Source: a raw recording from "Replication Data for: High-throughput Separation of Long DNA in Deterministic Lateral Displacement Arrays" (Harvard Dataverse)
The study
The authors pump purified DNA through deterministic lateral displacement arrays. In such arrays, each pillar row is slightly shifted, so objects above a critical size are expected to be pushed sideways while smaller ones follow the flow. They vary DNA length, concentration and pressure.

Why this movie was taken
It is one of many single-condition recordings used to measure where DNA lies across the channel. Here the sample is phage lambda DNA (48.5 kbp) at 6 µg/mL, the lower of two concentrations, in 5x TE with 3% beta-mercaptoethanol and Pluronic, at 500 mbar (about 3600 µm/s in the gaps). There are no cells. Grey is widefield fluorescence of DNA stained with YOYO dye; pillars are unstained. The view is the outlet region, with flow inferred to run bottom to top; sample enters the array along one side, beside DNA-free buffer. Pillar pitch is about 18 µm, gaps 2.8 µm, row shift 1/50. 10x, 1.6 µm/pixel; 220 frames, 101.7 ms apart (100 ms exposure), from 18.82 to 41.10 s of a 60 s recording. Flow start is unknown. Moving DNA is motion-blurred, single molecules are not followed, and apparent pattern motion may be aliased. Contrast is fixed.

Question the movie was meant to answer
How is the DNA distributed across the array outlet at this concentration and pressure, and does that distribution change over time?

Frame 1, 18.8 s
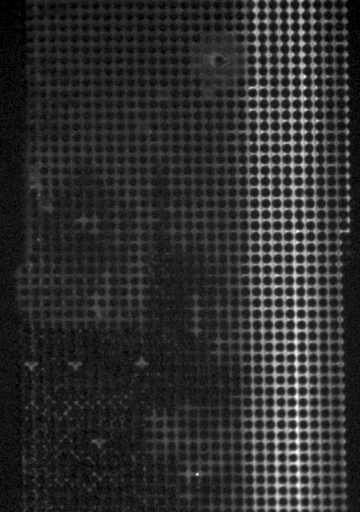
Purified lambda DNA, stained with YOYO, is being pumped through an array whose slightly shifted pillar rows should push objects above a critical size sideways while smaller ones follow the flow. From the standard empirical rule for round posts, the critical diameter here is roughly 0.6 µm. A relaxed lambda coil is about 1.4 µm across, so a rigid object that size would be displaced. DNA is soft, though, and shear in these gaps probably stretches and tumbles it faster than it can relax, so its effective size depends on the flow. The recording tests where the molecules leave at this low concentration, and whether that position is stable.

DNA already fills the outlet as a band on one side of the array. Its dense part is about six lanes wide, with a fairly abrupt inner edge; three or four progressively dimmer lanes separate it from the sidewall. Within it, one lane near the middle is brightest upstream, while farther downstream the signal is shared among several lanes. Whether this band marks displaced DNA or DNA still on its entry side cannot be decided without the inlet geometry.

The remaining array carries only weak, patchy signal, perhaps dilute or adsorbed DNA plus background. Its sharp-edged dark zones, V-shaped marks and bright speck may reflect device defects or trapped material. One exposure averages many molecules, so steadiness remains untested.

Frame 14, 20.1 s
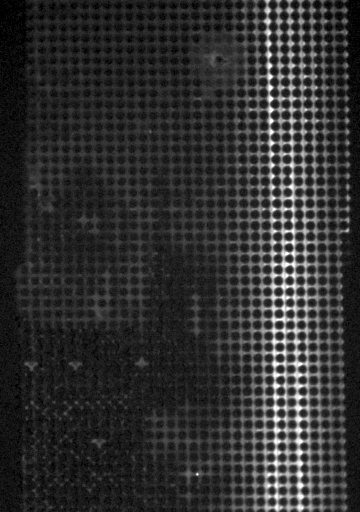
The DNA redistributes across neighbouring lanes within about a second, so the outlet pattern is not steady even at this low concentration. Molecules that were shared among roughly six lanes, with an abrupt inner edge, now crowd into two or three lanes. The former edge has softened into a dim shoulder reaching farther into the array. Near the upstream end two bright lanes are separated by a dimmer one; midway they lie side by side, and downstream one lane dominates. The narrowing deepened over the first second, but the downstream part briefly broadened again, so it was not a smooth focusing.

The crowded state also holds more DNA: summed across the band, the upstream signal is about a fifth higher than at 18.8 s. Sideways gathering alone would not do that, so more DNA is probably arriving, or moving more slowly, as well. The V-shaped marks and bright speck stayed put, which argues against an illumination change. DNA should cross this view in about half a second, so part of the change probably entered from upstream. Stretched DNA could also make the fluid elastic enough to destabilise the flow, but a fluctuating supply fits at least as well.

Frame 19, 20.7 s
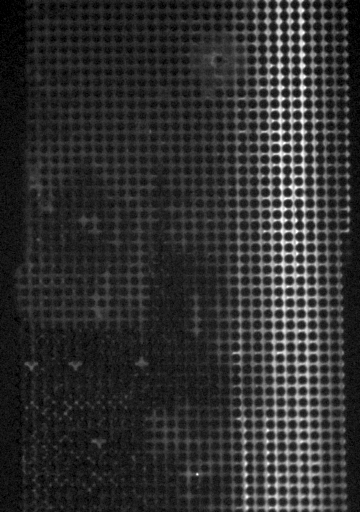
The lambda DNA band spreads out again, starting upstream, so the earlier crowding was one phase of a fluctuation. At the upstream end, molecules that had been crowded into two lanes now occupy about six dimmer ones. A bright line hugging the pillars forms along the inner edge about 0.2 s into the interval and extends downstream for roughly 14 rows. There, by 20.7 s, a bright dash crosses between two pillars: molecules step into the next lane toward the sidewall and continue as a fainter line. Flow-following molecules should take such a step about once in 50 rows in this array, so these are not held in the slanting lane as a displaced object would be. A stronger line has by then entered upstream, one lane closer to the sidewall. Farther downstream the DNA is still concentrated, now mostly in three lanes, with the brightest signal shifted toward the sidewall.

This upstream-first order fits the inferred flow direction and a disturbance carried in from outside the view. The line's tip advances at only a few hundred µm/s, below the average flow of about 1300 µm/s expected from flow conservation, probably because molecules leave the lane at the crossing. At 6 µg/mL lambda DNA is well below overlap (400 µg/mL is about four times overlap; PMC10893274), so bulk elasticity should be weak; local stretching or fluctuating supply both remain possible.

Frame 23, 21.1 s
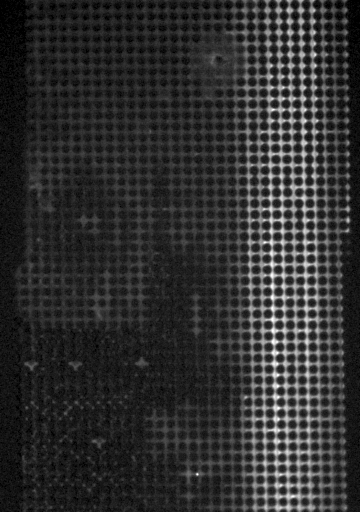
The lambda DNA is regathering upstream while the earlier, broader distribution is carried out through the downstream half, so successive states of the band cross the outlet in flow order. At the upstream end, molecules lining the inner edge lose their bright line by about 20.9 s, and the edge draws back roughly a lane toward the sidewall. One interior lane then strengthens and extends to mid-view by 21.1 s, already dominating less at the upstream end. Downstream, three bright lanes give way to about five dimmer ones.

The lane's front advances at very roughly 1000 µm/s, not far below the average flow, so transport of a disturbance formed upstream fits. The DNA summed across the band stays within about 5% through these changes, so gain in one lane alongside loss at the edge favours lateral redistribution over a simple supply change here. Elastic stress from stretched DNA could drive it, but remains unproven.

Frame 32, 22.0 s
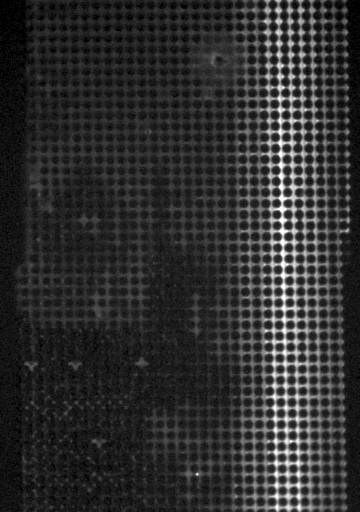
The DNA band passes another disturbance downstream and then regathers into one dominant lane, repeating the crowded, soft-shouldered state seen near 20.1 s. At about 21.3 s, molecules entering the view pile up in two adjacent lanes with an abrupt inner edge. This stretch advances about seven rows per 0.1 s, and by 21.5 s its upstream end has already given way to a softer inner edge. Its front moves at roughly 1300 µm/s, matching the estimated average flow, although aliasing is still possible. This strengthens the case that a concentration pattern formed upstream is being carried through.

Behind it, DNA gathers in one lane that dominates most of the view by 22.0 s, flanked by a dim shoulder of about three lanes on the inner side. A weaker sharp edge enters around 21.7–21.9 s, and upstream molecules are again shared among three lanes, so the focusing is not settling. Recurrent fluctuations driven by stretched DNA would fit, but pulsing at the inlet could produce similar repeats.

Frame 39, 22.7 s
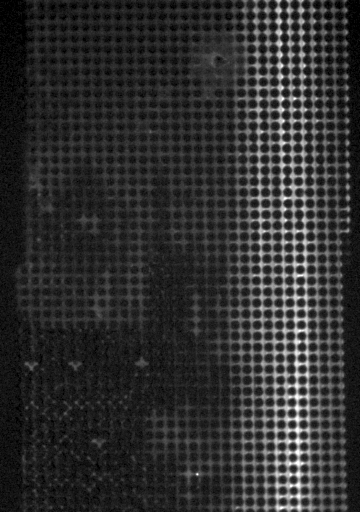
The lambda DNA goes through another spread-and-regather cycle, again in flow order. From about 22.1 s, molecules held in one dominant lane share two or three lanes through mid-view. A broader, dimmer stretch then enters upstream at 22.2–22.3 s, fills mid-view by 22.5–22.6 s and is in the downstream half by 22.7 s, consistent with transport near the estimated average flow. Lanes toward the inner side gain a little signal as the former peak fades, and a clearer inner edge returns. The dim stretch also holds about 15% less DNA in total than the state before it, so a brief drop in supply contributes alongside any sideways redistribution.

Behind it, DNA regathers from the upstream end, reaching mid-view by 22.7 s in a lane about one lane nearer the sidewall than the previous one, and the lost signal returns. Crowded states now recur at roughly one-second or shorter intervals, in neighbouring lanes rather than one fixed lane. Their source lies upstream of the view: a flow instability, an uneven sample, or fluctuations in the sample–buffer balance would all shift the lanes.

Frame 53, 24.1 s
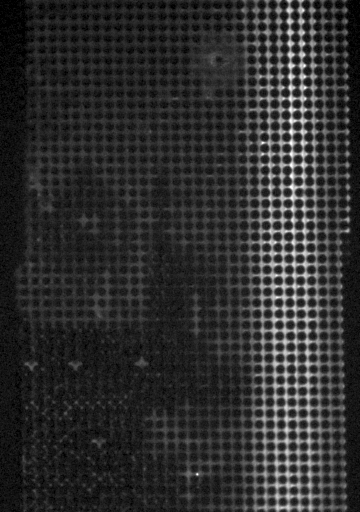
The DNA band crowds, partly spreads and regathers again, then flattens upstream, so successive states still pass through in flow order. By 23.2 s the molecules are packed into two adjacent lanes through mid-view. At 23.4 s upstream DNA is shared among about three lanes, and by 23.9 s one lane dominates through mid-view, though the upstream end is already more even. By 24.1 s that focused stretch occupies the downstream half, while behind it the molecules are spread almost evenly over about five lanes.

The upstream inner edge has also drawn back one to two lanes toward the sidewall, so this flatter profile is not simply the earlier broad state. Peak, shoulder and total fall together: the band holds roughly a fifth less DNA at 24.1 s than in the crowded state near 23.0 s, so less DNA is probably arriving, whatever sideways mixing accompanies it.

The crowding recurred within about one lane of its position at 22.7 s, so a preferred path may exist, set by the pillars or by the sample–buffer boundary. What makes the DNA gather on it is not visible here.

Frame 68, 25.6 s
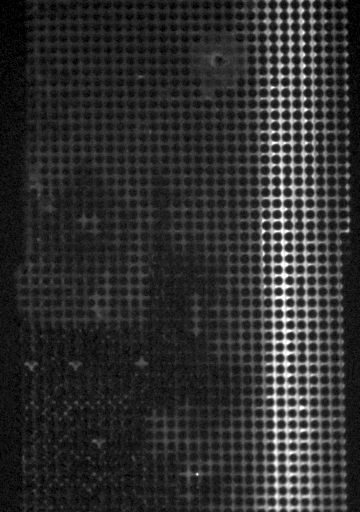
The lambda DNA spreads and then regathers, with both states again moving through in flow order. From 24.3 s, molecules entering the view extend about one lane farther into the array, lining its inner edge; this edge reaches mid-view by 24.6 s. By 24.9 s most of the outlet holds a broad, dim band. The upstream edge then draws back toward the sidewall at 25.1 s, and by 25.3 s incoming DNA is packed into about two lanes. That crowded stretch occupies mid-view at 25.6 s, bounded by an abrupt inner edge, while molecules behind it are already shared among about three lanes.

The crowding front advances at roughly 1000 µm/s, consistent with carriage by the flow. The amount of DNA changes with the pattern: apart from a partial recovery at 24.3 s the band stays depleted until about 25.1 s, then gains about a fifth within 0.2 s as the crowded stretch enters. Edge retreat just before the peak rises suggests some sideways gathering, but the simultaneous gain means extra DNA is arriving too. Uneven sample or an unsteady sample–buffer balance could produce this order; elastic stress in stretched DNA remains possible.

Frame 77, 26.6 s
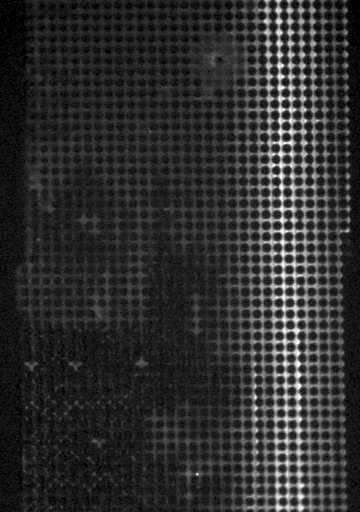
The lambda DNA relaxes from its crowded state into a softer-edged one, then enters the outlet with a new sideways structure. The packed stretch with the abrupt inner edge is carried downstream through 25.9 s, followed by molecules shared among three or four lanes. By 26.2–26.3 s most of the view holds one or two dominant lanes with a dim shoulder reaching farther into the array, as near 22.0 s.

By 26.6 s, upstream DNA traces two thin, scalloped lines hugging the pillars about four lanes apart, with bright lanes between them. One line lies within the inner shoulder and the other on the sidewall side of the core, where DNA continues beyond it. Such lines therefore need not mark only the edge of the DNA band, as my earlier notes implied. A simple supply change would not easily make two separate lines. Molecules probably gather along particular streamlines upstream, perhaps through elastic stress in stretched DNA, though folding of sample and buffer layers could look similar.

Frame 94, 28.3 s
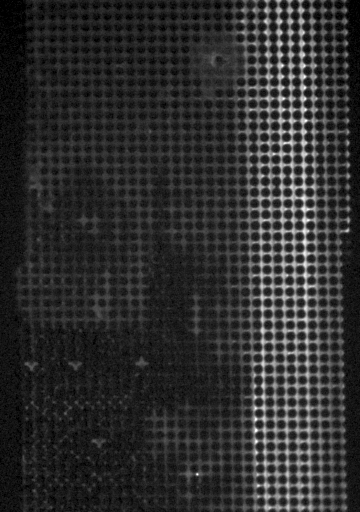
The lambda DNA passes through another gathered state and then spreads into a broader, thinner one that nearly fills the outlet band by the end of the interval. The inner scalloped line from 26.6 s is carried into the downstream half by 26.9 s, and by 27.2–27.4 s molecules have regathered into a bright core with a soft inner shoulder. At 27.7 s a new line hugs the pillars upstream, one lane farther into the array, this time at the band's abrupt inner edge. Its front advances roughly 23 rows by 28.0 s, or about 1400 µm/s, again near the estimated average flow.

By 28.3 s DNA is shared among about five or six lanes almost throughout, with a lower peak. The upstream edge has already drawn back about a lane, so this state is probably not permanent. The core loses much more than the inner lanes gain: the upstream band holds about a quarter less DNA than at 27.7 s. Reduced supply or dilution therefore accounts for much of the flattening, with sideways spreading at most a part of it.

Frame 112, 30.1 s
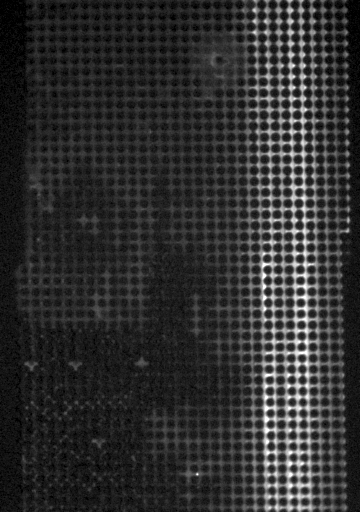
The lambda DNA passes through another gather–spread–gather sequence, ending in a two-line structure like that at 26.6 s. Molecules focus into one interior lane with a soft inner shoulder, reaching mid-view by 28.9 s. A thin line hugging the inner edge enters upstream at 29.2 s, and by 29.5 s DNA is shared among about six lanes with an abrupt edge. By 29.8 s upstream DNA has regathered into two bright lines about three lanes apart, the inner one roughly a lane nearer the sidewall than the former edge. These fill much of the upstream half by 30.1 s. The two-line state also carries more DNA than the broad one at 29.5 s, by about a sixth. Recurring lines suggest preferred paths, but layered sample and buffer delivered in pulses could recur in the same way.

A small fluorescent object, possibly a DNA clump, crosses the DNA-poor side between 28.6 and 29.1 s at about 1430 µm/s, close to the estimated average flow. It stays in one slanting pillar lane for about 40 rows and so drifts nearly a lane away from the DNA-rich sidewall. That is how an object above the critical size should travel, whereas a flow-following one would be expected to step back across the pillars about once in 50 rows.

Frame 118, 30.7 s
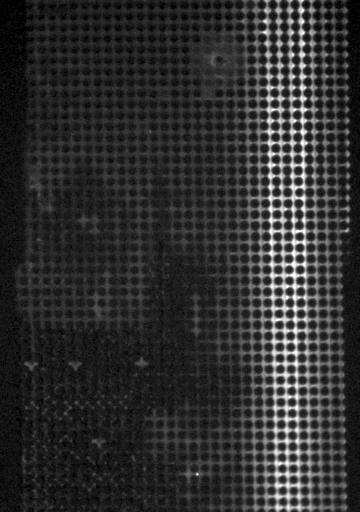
The lambda DNA closes up from two separate lines into a single core, entering upstream and moving downstream with the flow. The inner line's leading end advances about six or seven rows per 0.1 s and nears the downstream end by 30.4 s. That is roughly 1100–1300 µm/s, consistent with carriage by the flow, though aliasing remains possible. Behind it, incoming molecules gather progressively closer together. The inner line gives way to a lane nearer the sidewall while the outer one is replaced by a lane farther in, leaving two or three crowded lanes upstream by 30.7 s. A dim shoulder now replaces the abrupt inner edge there, while separated lanes remain downstream.

Because both sides converge, a simple sideways shift of the sample–buffer boundary explains this poorly. Changing sample width could still squeeze the band, but elastic gathering of stretched DNA upstream is also plausible. The change is fairly smooth over about half a second, so the two-line state seems to be a phase leading into the crowded one.

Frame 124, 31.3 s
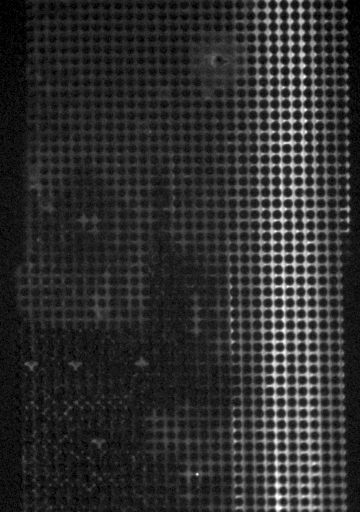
The lambda DNA spreads out of its crowded core, and some molecules now reach farther into the array. The packed stretch is carried into the downstream half by 31.1 s. Behind it, molecules share about five or six dimmer lanes, a state filling most of the band by 31.2 s. From 30.9 s DNA also gathers in a thin line against the pillars, separated from the core by two or three dim lanes. It follows the gently slanting pillar lanes, which may guide it once the molecules arrive there.

The line's leading end advances unevenly, averaging perhaps 800 µm/s, and by 31.3 s a gap several rows long interrupts it. A steady sample–buffer boundary would not break this way; intermittent upstream ejection, perhaps driven by elastic stress, is plausible, though aliasing limits the speed estimate. At the upstream end, one lane is already regaining dominance while the line persists, so gathering and outward spreading can coexist.

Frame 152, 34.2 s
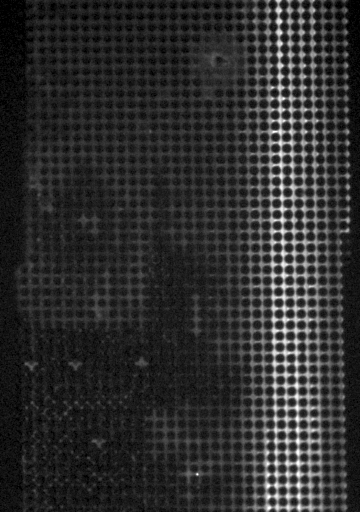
The lambda DNA spreads and regathers, and the end of the interval brings another broader state in from upstream. At 31.5 s the last piece of the thin line outside the core ends in a bright dash crossing between two pillars, so its molecules step one lane toward the sidewall and run on beside the band. This is the sidestep expected of molecules that follow the flow rather than the slanting lanes. By 31.8 s molecules form two thin bright lines about two lanes apart through mid-view, and by 32.2 s they share five or six lanes across most of the outlet. An abrupt inner edge still extends well into the array. From 32.8 s DNA concentrates in a lane nearer the sidewall. By 33.7 s incoming molecules crowd about one lane farther inward, with the former edge reduced to a dim shoulder.

At 34.2 s that crowded stretch occupies mid-view and downstream, while upstream DNA is shared among about five lanes, bounded by a new line inside the shoulder. Because focus shifts between neighbouring lanes while the shoulder persists, core and shoulder probably rearrange partly independently. Uneven mixing at the sample–buffer boundary could do this, as could elastic gathering of stretched DNA.

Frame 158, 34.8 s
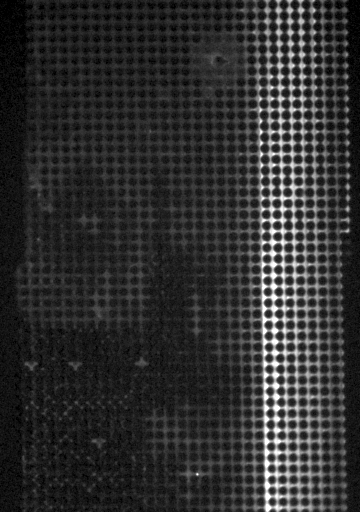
The lambda DNA gathers against the inner edge of its band, reversing the profile. At 34.2 s most of the outlet held a central core with a soft shoulder toward the array interior. By 34.8 s molecules in the upstream half are densest in the two innermost bright lanes and thin out gradually toward the sidewall. The edge line leads this change, advancing about 30 rows in 0.6 s. Crowding behind it becomes clear upstream at 34.5–34.6 s and reaches mid-view by 34.8 s, while the broader state ahead is carried downstream.

The edge front averages roughly 900 µm/s, somewhat below the estimated mean flow; DNA hugging pillars may travel in slower fluid. The upstream band gains about a tenth in total as it crowds, while the lanes toward the sidewall dim, so molecules have probably both gathered sideways and arrived in greater number. An inward-moving sample–buffer boundary could place the edge there but would not by itself concentrate DNA beside it. Elastic stress in stretched DNA, or a richer layer of sample arriving on that side, could.

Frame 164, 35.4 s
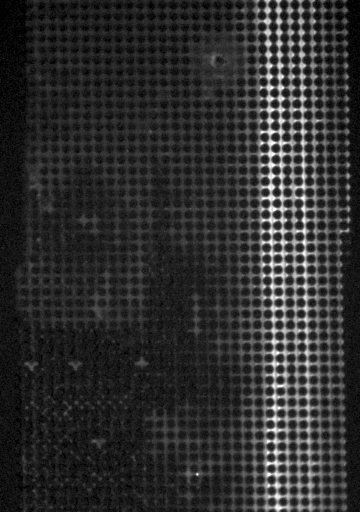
The lambda DNA splits from one crowded inner-edge core into two separate concentrations, again starting upstream. The crowded stretch from 34.8 s is carried on and by about 35.1 s fills most of the downstream half, with its abrupt edge intact. Behind it, from about 35.0 s, the innermost upstream lane dims, and molecules gather in a second line two or three lanes closer to the sidewall. By 35.2 s both lines are clear there. By 35.4 s the second line has reached the downstream half, roughly 1000 µm/s and consistent with carriage by the flow, while upstream both lines dim and the inner edge softens.

The second line gains far less than the inner edge loses: the upstream band holds nearly a fifth less DNA at 35.4 s than at 34.8 s. The split therefore coincides with a fall in supply as well as any sideways shift. At 30.7 s I took the two-line state as a phase leading into crowding; here it follows crowding, so the order is not fixed. Folded sample and buffer layers could deliver DNA along several streamlines in changing amounts; elastic gathering is also possible.

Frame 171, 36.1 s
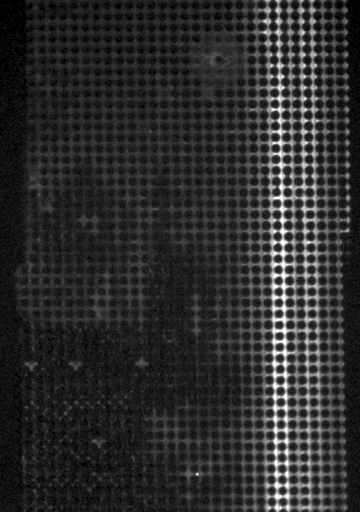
The lambda DNA keeps its two-line arrangement, but molecules shift from the sharp inner edge into a strong core with a softer shoulder. The sharp-edged stretch present downstream at 35.4 s is carried on. Behind it, DNA gathers upstream in one or two lanes by 35.6–35.7 s, is shared more evenly near the upstream end at 35.9 s, then regathers, so that by 36.1 s a dominant core fills the upstream half and reaches mid-view. In the downstream half the main concentration now lies about one lane nearer the sidewall, while a weaker second line persists two or three lanes beyond it.

The core brightens although the band as a whole does not recover: total upstream signal stays near its reduced level from 35.4 to 36.1 s. Here the gain in the core lanes does point to molecules arriving on fewer streamlines rather than in greater number. Both lines survive the flicker, so the two paths can be fed together for at least half a second. Elastic stress could be modulating preferred streamlines, though layered sample and buffer at a fluctuating boundary would look much the same.

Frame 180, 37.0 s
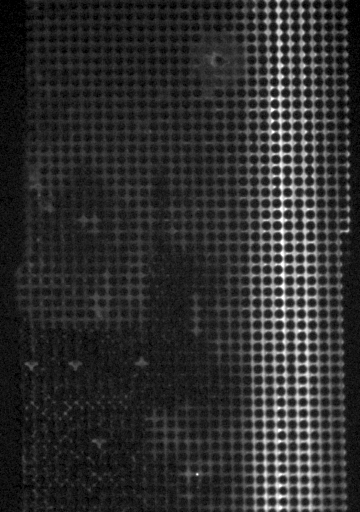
The lambda DNA spreads from a single dominant core into a broad, nearly even band, in two steps rather than one smooth relaxation. The core from 36.1 s is carried through to the downstream end by about 36.3–36.4 s, while the molecules behind it are already losing focus. By 36.5 s incoming DNA is shared among more lanes, but at 36.7 s one lane partly recovers, with a weaker second line about three lanes closer to the sidewall. By 36.9 s the lanes between them have filled in, and by 37.0 s DNA in the upstream half occupies five or six similarly bright lanes. An abrupt inner edge has replaced the soft shoulder there.

The old core lane stays brightest downstream, so its path persists as the rest fills. The lanes fill in without the core losing much, and the upstream band gains about a sixth in total between 36.5 and 37.0 s. The broad state is therefore made largely by DNA arriving on additional streamlines, rather than by the core emptying sideways within the view. Mixed or folded sample and buffer layers upstream would do this; a loss of elastic focusing there is also possible.

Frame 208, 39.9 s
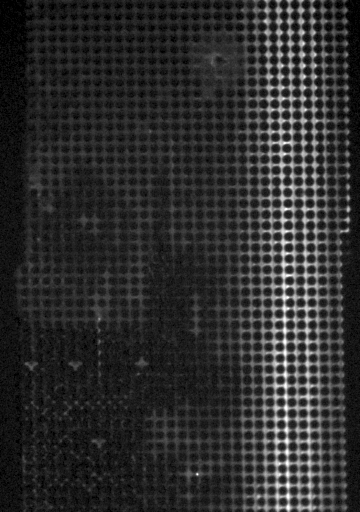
The lambda DNA gathers, swings toward the sidewall, flattens and refocuses, so the outlet distribution is still not settling. By 37.5 s molecules crowd into two lanes through mid-view. At 37.9 s the DNA entering upstream is instead densest about three lanes nearer the sidewall, and by 38.5 s that concentration occupies mid-view, while a weaker line persists along the inner edge. Incoming DNA then spreads over about six dimmer lanes, filling most of the outlet by 39.4 s. By 39.9 s one core lane with a soft inner shoulder has re-formed upstream and through mid-view.

That core returns to nearly the same mid-view lane as at 37.0 and 37.5 s, so a favoured path probably exists but does not confine the DNA. Elastic stress upstream could repeatedly displace molecules from it, although an unsteady sample–buffer boundary remains possible.

At 39.9 s a probable DNA clump streaks about six rows on the DNA-poor side, implying roughly 1000 µm/s or more, compatible with the estimated flow.

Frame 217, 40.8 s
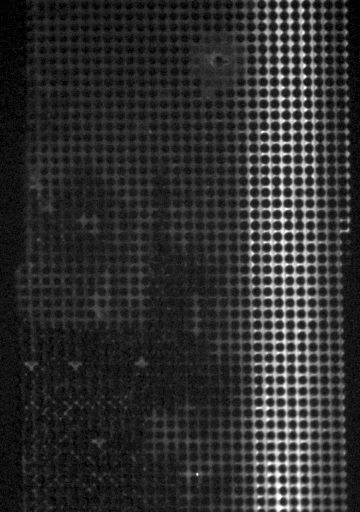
The lambda DNA loosens its single core and spreads inward, replacing the soft shoulder with an abrupt inner edge. The focused core persists through 40.2 s. By 40.4 s, upstream molecules share about four lanes, and an edge line appears at the upstream end at 40.5 s. By 40.8 s it passes mid-view, bounding about six bright lanes. At the upstream end, one or two lanes are already brightening again.

The edge advances steadily at about eight rows per 0.1 s, or roughly 1400 µm/s, so it is carried in at the mean flow speed rather than sharpening in place. The new edge lane gains strongly, the lane beyond it stays dim throughout, and the core loses nothing: the upstream band holds about a sixth more DNA at 40.8 s than at 40.2 s. A wider or richer sample stream entering from upstream explains this more simply than sideways gathering.

The probable clump from 39.9 s continues through the DNA-poor side until about 40.2 s at roughly 1250 µm/s, directly supporting the inferred flow direction. It keeps to one slanting pillar lane throughout, as an object large enough to be displaced should.

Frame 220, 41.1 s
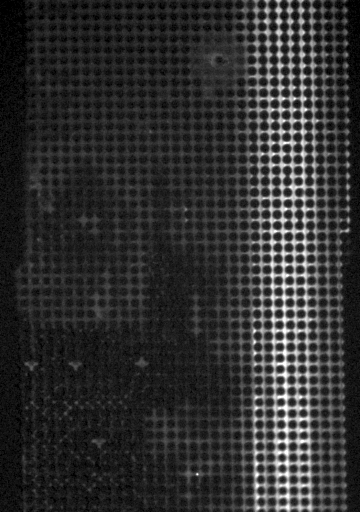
The lambda DNA regathers behind the broad state without losing its abrupt inner edge, and the recording ends with the outlet still changing. The six-lane band from 40.8 s is carried downstream. Behind it, molecules first crowd into one or two core lanes at 40.9 s. From 41.0 s a thin line along the inner edge brightens again upstream, and a third concentration appears toward the sidewall. By 41.1 s these are three bright paths separated by dimmer lanes. The core's front advances roughly five or six rows per 0.1 s, about 1000 µm/s, consistent with carriage by the flow.

The paths brighten together while the upstream band holds more DNA than at any earlier time, about a fifth above its average, so a richer supply contributes as well as any sideways gathering. Folded sample and buffer layers or elastic stress upstream could shape the separate paths. Over these 22 s, DNA stays in a band on one side of the array, while its internal profile, inner edge and total amount change within a second, showing no trend toward steadiness. The cause remains unproven.

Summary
Purified lambda DNA, pumped through a shifted pillar array, can stretch and tumble in the narrow gaps, so its effective size, and hence its path, depends on flow. Throughout 18.8–41.1 s the DNA stayed mainly in a band on one side of the array, dense over five to six lanes and dimmer over the last lanes to the sidewall. Within it, molecules repeatedly gathered and spread: shared lanes with an abrupt inner edge (18.8 s), a crowded core with a soft shoulder (20.1, 22.0 s), separate lines (26.6, 30.1, 35.4 s), a broad, nearly even band (28.3, 37.0 s), and three bright paths at 41.1 s. New states appeared upstream and were carried through at about 1400 µm/s, matching the estimated mean flow, so they formed upstream. Total DNA in the band also varied, roughly 20% either way, and crowded states tended to hold more DNA while the flattest held least. Changing supply is therefore part of the cause, along with changes in which streamlines carry the DNA. Elastic stress from stretched DNA remains possible but unproven: at 6 µg/mL the solution is well below overlap, whereas large DNA waves in related pillar arrays were described at about four times overlap (PMC10893274).

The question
The movie largely answers the question. DNA is strongly concentrated on one side, with only weak signal across the remaining array, in every frame. The distribution inside the band changes in a few tenths of a second, without a clear period: compare the shared lanes at 18.8 s, soft-shouldered core at 22.7 s, separated lines at 30.1 and 35.4 s, and three paths at 41.1 s. No trend toward steadiness is visible, so a time average is needed. Over the length of the view the DNA pattern runs straight along the channel, although the pillar lanes slant by nearly one lane, so most of this DNA is following the flow here rather than being displaced. Its displacement before this view cannot be judged, because the inlet is unseen. In companion recordings the band at 200 mbar (concentration inferred to match) lies about two lanes farther from the sidewall and its pattern moves at about 500 µm/s, while 117 µg/mL at 10 mbar is steady. Position and unsteadiness therefore seem to depend on the flow, though concentration also differs in the steady case.

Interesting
First, DNA repeatedly concentrates in two or three lines with dimmer lanes between them (26.6, 30.1, 35.4, 41.1 s). The lines are clear; the cause is uncertain. Imaging farther upstream with a small-molecule dye in the sample would help: folded or pulsed layers should carry dye and DNA together, whereas DNA gathering should separate them.

Second, some of the thin edge lines sidestep. At 20.7 and 31.5 s a line ended in a bright dash crossing between two pillars into the next lane toward the sidewall, the step a flow-following molecule takes in a shifted array. Confidence in the crossing is high. Millisecond exposures and sparsely labelled DNA would show how often single molecules do it.

Third, small bright objects crossing the DNA-poor side (28.6–29.1, 39.7–40.2 s) do the opposite: each kept to one slanting lane for about 40 rows, drifting away from the DNA-rich sidewall as an object above the critical size should. They may be DNA clumps. Their paths are well supported, their identity is not. DNase treatment or filtering the sample would test this.

